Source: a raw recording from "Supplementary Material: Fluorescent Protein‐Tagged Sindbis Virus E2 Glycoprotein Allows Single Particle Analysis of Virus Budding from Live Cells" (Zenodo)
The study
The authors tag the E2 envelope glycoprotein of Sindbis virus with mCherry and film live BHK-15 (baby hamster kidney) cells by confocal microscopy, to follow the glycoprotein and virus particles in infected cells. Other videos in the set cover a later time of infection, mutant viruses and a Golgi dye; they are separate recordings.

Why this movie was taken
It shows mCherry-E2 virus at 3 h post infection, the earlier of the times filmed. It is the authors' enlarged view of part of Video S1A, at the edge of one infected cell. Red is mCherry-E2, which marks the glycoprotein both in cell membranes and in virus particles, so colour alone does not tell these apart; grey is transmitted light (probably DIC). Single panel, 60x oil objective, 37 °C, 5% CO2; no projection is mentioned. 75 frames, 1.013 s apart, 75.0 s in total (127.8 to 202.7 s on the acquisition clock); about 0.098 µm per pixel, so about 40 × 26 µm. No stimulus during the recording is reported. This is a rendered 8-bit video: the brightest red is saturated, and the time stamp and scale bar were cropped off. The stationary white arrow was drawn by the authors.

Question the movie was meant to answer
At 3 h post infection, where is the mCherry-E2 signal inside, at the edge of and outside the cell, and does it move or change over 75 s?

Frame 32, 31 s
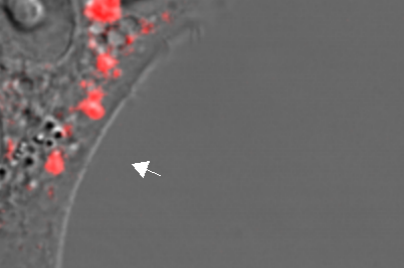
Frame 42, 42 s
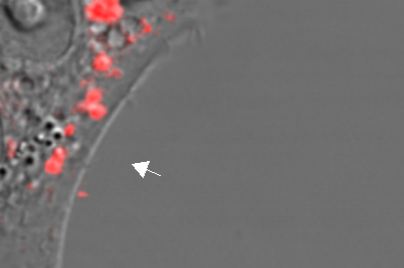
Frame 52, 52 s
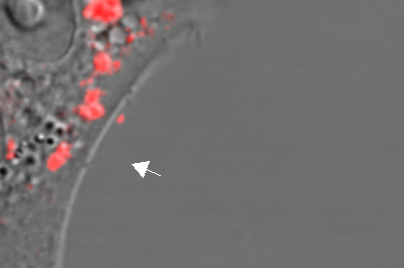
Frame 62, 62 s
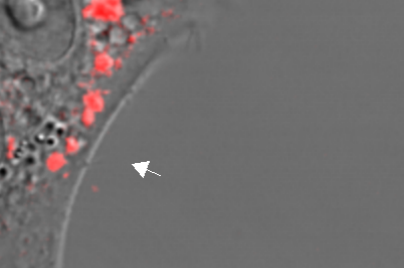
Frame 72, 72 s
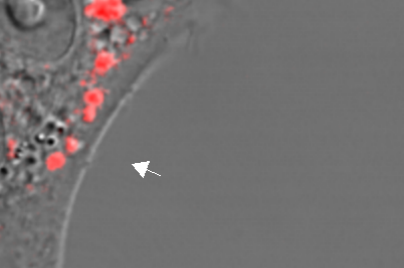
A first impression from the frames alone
Extracellular E2 particles appear only next to the cell, in a burst of about 22 s. Seen: labelled objects appear outside at 40, 42, 46, 52, 53, 55, 56, 59 and 62 s, with traces on the margin at 43, 50 and 51 s. None appears before 40 s or after 62 s, and none in the wide expanse of medium farther out. The best short sequence is a faint speck on the margin at 51 s, a bright object just outside at 52 s and faint streaks farther out at 53 s. Established: a free particle of about 70 nm should diffuse several micrometres per second. Inference: repeated appearances close to the cell fit intermittent local release better than particles spread evenly. One larger or loosely held particle revisiting the edge, debris, or inoculum would also fit. Crossing of the membrane is not seen. If this is release, it occurs with no visible E2 lining at the margin.

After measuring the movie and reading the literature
Red specks beside a cell: one or several?
In one film of one infected cell edge, bright red virus-like specks appear just outside the cell in 8 of 75 frames, all within 22 seconds and never two at once, so one particle drifting in and out of focus may explain them as well as several viruses being released, and the film cannot settle which.

The tests that would settle this could not be run: no z-stacks, no cell-free field, no synthesis block, no raw S1A. Everything below is one episode at one cell edge.

Sindbis virus leaves hamster cells by budding at the plasma membrane, and the authors present this movie as budding at 3 h, with one particle moving away. The first reader saw specks only beside the cell, for about 22 s, and read intermittent local release.

The specks are real. An object lies 0.6-3.1 µm outside the margin in 8 of 75 frames (40 to 62), and a bright one sits on the margin in frame 46, with weaker traces in 43, 50, 51 and 54. None of comparable brightness lies beyond 3.5 µm in any frame, where pasted copies were always recovered. The crowding beside the cell is beyond chance only if the sightings are independent (p = 3e-8). If they are one object, n is 1 and p is about 0.11.

Independence is doubtful. There are never two outside objects at once, and time-ordered positions are closer than shuffled ones (0.95 against 4.1 µm²/s, p = 0.0003; p <= 0.002 whichever sighting is dropped). But this leans partly on adjacent frames. When these are linked, p is 0.018 to 0.051, and up to 0.29 with looser links; path length for the outside objects gives 0.062. Simulated separate releases match rarely along a 20 µm margin (1.1%) but often from 10 µm (23%) or 5 µm (79%). One wandering object is thus only a narrow favourite, about 50%, over several releases from a short stretch.

Neither is a simple free virion story. A single 80 nm sphere at about 8 µm²/s never reproduced the sightings; even 1 µm²/s did so in only 2-8% of runs. A single object would have to be a clump, hindered or loosely held. Which of these, and whether it was newly made or left from an inoculum at MOI 50, is untested. No membrane crossing is seen.

Could the presentation have produced it? This is a rendered crop of S1A and a 75 s excerpt starting at 127.8 s; no projection or averaging is mentioned. Clipping at zero can hide dim or defocused particles and membrane E2; the crop hides distant medium; one optical section turns a continuous path into intermittent flashes. These could create both the 'burst' and the 'only here' appearance, though not the specks themselves.

The nearest opened paper is the source, PMC4690852, which already reports these particles as budding virions; Figure 6 was not viewed. What is left is the count and a caution: sightings in one plane are not separate budding events. S5B cannot test it.

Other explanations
1) Several virions released from a short stretch of margin, near the authors' reading; about 35%. For: margin at 51, outside at 52, farther at 53 s; free virions should leave the slice quickly, giving gaps and one-at-a-time views; 5-10 µm release stretches fit the step sizes; the non-budding mutant is reported to lack released particles (not viewed). Against: never two at once; the 40 s object is first seen 3.1 µm out; no membrane crossing seen.
2) Separate residual inoculum or debris particles; about 13%. For: MOI 50 with medium replaced; no washing is described for imaging cultures in the passages read; an S1B single-object bias to the margin would be p about 0.11. Against: 0 detections farther out in 75 frames. Input or debris could also be the one object.
3) Noise, compression, bleed-through or focus jump; <2%: peaks 28-145 against about 14 at most for the far detections listed; margin stable.

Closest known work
PMC4690852 (opened in passages) is nearest: same movie, same specks, called budding virions. Left as new: only the count (8 of 75 frames, one at a time) and the warning that they may not be separate events.
PMC5312085 (opened in passages): same group's E2-tagged Sindbis; virions bud from or stay with filopodia, so association after release is already described; no 22 s margin episode in the passages read.
Search results only, not opened: PMC2766258 (HIV-1 release followed from assembly sites); PMC9412521 (herpes simplex virus confined and free diffusion at cell surfaces); PMC2592694 (dengue diffusing along the surface before capture). Similar behaviour, different viruses, the last two at entry.

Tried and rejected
Noise or threshold artefact and a focus or stage jump at 40 s: rejected. Uniform spread of independent particles: rejected, but this does not apply if there is one object. Free 80 nm single virion: not reproduced at any slice thickness tried. My first claim of 65% for one object, and that margin crowding 'is not chance': withdrawn after a check and the n = 1 argument. Strict up-then-down path: not kept; the return leg zigzags. S5B as replicate: automatic detections there were dominated by filopodia and stained structures.

